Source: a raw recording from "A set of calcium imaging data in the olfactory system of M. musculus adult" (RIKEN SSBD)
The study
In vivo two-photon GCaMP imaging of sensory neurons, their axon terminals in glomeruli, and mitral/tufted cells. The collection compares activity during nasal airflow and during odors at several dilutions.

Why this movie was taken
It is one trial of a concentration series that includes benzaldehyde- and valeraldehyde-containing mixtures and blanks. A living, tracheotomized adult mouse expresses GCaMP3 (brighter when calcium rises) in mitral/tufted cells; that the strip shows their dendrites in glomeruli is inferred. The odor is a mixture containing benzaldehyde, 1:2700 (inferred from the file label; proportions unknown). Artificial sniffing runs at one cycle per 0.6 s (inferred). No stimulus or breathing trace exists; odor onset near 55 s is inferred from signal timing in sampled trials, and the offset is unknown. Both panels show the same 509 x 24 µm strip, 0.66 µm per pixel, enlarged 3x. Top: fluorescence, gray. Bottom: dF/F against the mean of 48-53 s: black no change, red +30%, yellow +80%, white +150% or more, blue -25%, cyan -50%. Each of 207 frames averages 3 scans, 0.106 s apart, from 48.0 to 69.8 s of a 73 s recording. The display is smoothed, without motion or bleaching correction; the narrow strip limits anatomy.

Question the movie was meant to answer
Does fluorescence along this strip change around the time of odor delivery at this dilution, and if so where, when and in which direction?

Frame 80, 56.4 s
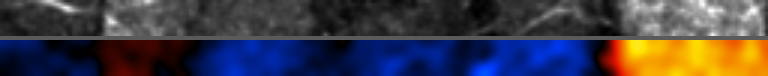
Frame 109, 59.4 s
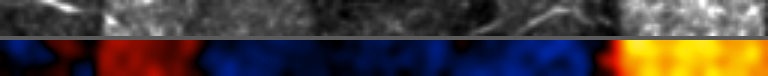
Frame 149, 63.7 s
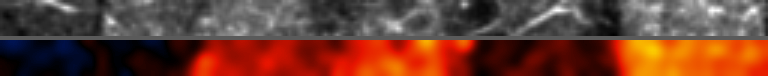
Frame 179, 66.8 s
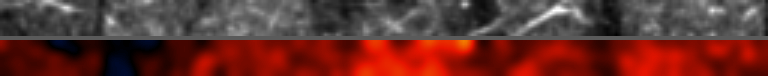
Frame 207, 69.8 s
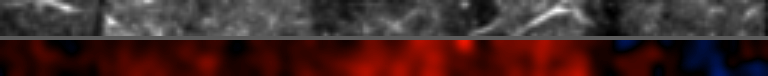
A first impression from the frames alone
The tuft loses its sniff peaks, dips, then refills to a high plateau with almost no large sniff swings. Seen: the kymograph has clear sniff bands until about 61.4 s, a low period near 61.5-62 s, then a smooth plateau around 62.5-64.5 s and a slow decline. The notes measure a fall to about +30% and a refill to about +55%. Established: purified GCaMP3 releases calcium within a fraction of a second, so the indicator alone should not hold a plateau for seconds. Inference: a second, tonic source of excitation replaces the sniff-locked volleys. Candidates are recurrent excitation or plateau depolarization among sister cells, slow receptor currents, release from inhibition at odor offset, or residual odorant that is no longer pulsed by the sniff. The dip before the refill fits less well with simple washout.

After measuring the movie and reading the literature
After odor, one glomerulus pulses opposite its neighbors
In one mouse, after one odor apparently ended, a strongly driven spot in the smell-processing part of the brain dipped, brightened again for seconds, and pulsed about half a sniff out of step with its neighbors, in all three trials of that odor but not with a second odor or no odor.

What cannot be tested here comes first: there is no odor or airflow trace, no axon-terminal movie of this tuft, and the likely source paper, whose subject is sniff phase, could not be read. Cause and priority are therefore open.

The right-hand tuft, presumably one glomerulus, answers the benzaldehyde mixture with large sniff-locked calcium peaks from 55.3 s. Near 61.3 s, about when suppressed neighbors recover (offset, inferred), it drops within 0.4 s, refills over two seconds and declines. The first reader saw this correctly. But the plateau is not free of sniffing: modulation is 7.7 units against 14.3 before odor and 33.6 during it, growing to 12, and displaced by about half a cycle. After odor the tuft opposes its neighbor M4 in 12 of 12 cycles here, 12 of 12 at 1:300 and 10 of 12 at 1:100, where several cycles are too flat to judge. It does so in 0 of 12 with valeraldehyde and 0 of 12 in the blank, and in 0 of 10 pre-odor cycles in each movie. Four other regions never oppose M4 after odor in the main movie, so ventilation continued.

Processing is an unlikely cause. Tuft and M4 are scanned together with the same averaging, columns agree, motion and clipping are negligible, and a synthetic refill added to the blank was recovered in phase in 9 of 9 windows.

Measurements that limit the claim: at 1:100 the opposition begins during the odor (6 of 7 cycles). Only 4 of 6 strongly driven region-trials show it afterwards, three of them this tuft. Large phase shifts during odor occur elsewhere. The second harmonic cannot separate sign reversal from a 0.3 s delay. File numbering suggests dilution is confounded with trial order.

The dip is deeper and the refill later at stronger odor: upturn at 62.1, 62.6 and 66.3 s, while neighbor M3 rises at 61.2-61.7 s in the same trials. I infer adaptation or spike failure in this glomerulus's input, recovering as odorant clears (about 45%). Trapped odorant flushed at inhalation (22%) and sniff-locked lateral inhibition on a tonic drive (20%) remain. The reader's tonic bulbar source is possible but unshown; M3 holds an equal plateau in phase.

Post-odor M/T activity is known (PMC13066794). What may be new is the half-cycle shift afterwards, in one glomerulus of one mouse, 3 of 3 benzaldehyde trials. Terminal imaging with odor and airflow recorded would decide.

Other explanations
1. Residual odorant in mucus, nose or tubing, re-equilibrating between sniffs and flushed by clean air at inhalation (about 22%). For: gives a plateau and an opposed rhythm. Against: alone it predicts more signal, not a deeper and longer dip, with stronger odor. Needs an odor-concentration trace; overlaps the best explanation.

2. Sniff-locked inhibition from neighbors onto a tuft held up by tonic drive, recurrent excitation or plateau depolarization (about 20%). For: M2-M4 pulse near their usual phase while the tuft is opposed; spatial weighting changes. Against: M3 has an equally high plateau (post peak 105, 123, 119) yet 0 of 36 opposed cycles, so a plateau alone is not enough.

3. Bulb-wide release from inhibition as the timer (about 8%). For: M3 reaches half its rise at 61.65 s at 1:2700, near the tuft's refill. Against: M3 half-rise is 61.23 s and 61.33 s at 1:300 and 1:100, while the tuft turns up at 62.6 and 66.3 s.

4. Trial order (fatigue or damage easing over trials) instead of dilution: not separable, affects only the dilution trend. Not a rival for the opposed rhythm itself.

5. Artefact or processing (about 3%): tested, disfavored. Remaining probability: other.

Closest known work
Nearest opened: PMC13066794 (passages), mouse M/T glomerular GCaMP6f and locust PNs. Same: post-odor OFF activity lasting seconds. Differs: ON and OFF ensembles nearly exclusive, whereas this tuft does both; no sniff-resolved phase in the passages found; authors say concentration and mixtures remain untested. Left as new, if the unread source does not show it: a seconds-long half-cycle shift of sniff rhythm in one driven glomerulus after odor.

PMC8059884 (passages): glutamate onto MT dendrites. Same: slow returns after offset, and MT dynamics follow presynaptic input. Differs: no dip-refill or inversion in passages read.

PMC11908152 (passages): non-monotonic M/T concentration responses, benzaldehyde included. Differs: the fall is a smaller response, not a within-trial collapse; no post-odor phase.

PMC6397952 (passages): M/T cells signaling concentration decrements. Differs: sniff-by-sniff spike counts.

PMC5179112 (passages): sensory input shifts MTC respiratory phase, during stimulation rather than after.

PMC6597857 (passages): inhalation-linked dynamics; no matching result. PMC5890244: no matching result. PMC4585128, PMC3027679: no passage matched my words.

Not open, so untested leads: PMC3761593 Patterson 2013 afterimage, PMC3098702 Ghatpande and Reisert 2011.

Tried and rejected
Airflow stopped: rejected, M4 and four other regions keep rhythm; L0-M3 have 0 of 12 opposed post-odor cycles at 1:2700. Opposed halves cancelling, motion, duplicates, clipping: rejected. Fit artefact from a smooth refill: rejected by injection, 9 of 9 windows in phase. Indicator decay: rejected. Harmonic test of inversion versus delay: run, inconclusive. Generality across driven regions: went against, 4 of 6. Restriction to the post-odor period: went against at 1:100, tuft 6 of 7, L1 6 of 7 and L0 5 of 7 odor cycles opposed to M4; M4 itself shifts 50 deg there. Large phase shifts also occur during odor elsewhere, e.g. M2 119 and L0 142 deg at 1:100, M3 102-104 deg in two trials. All ten literature searches used.

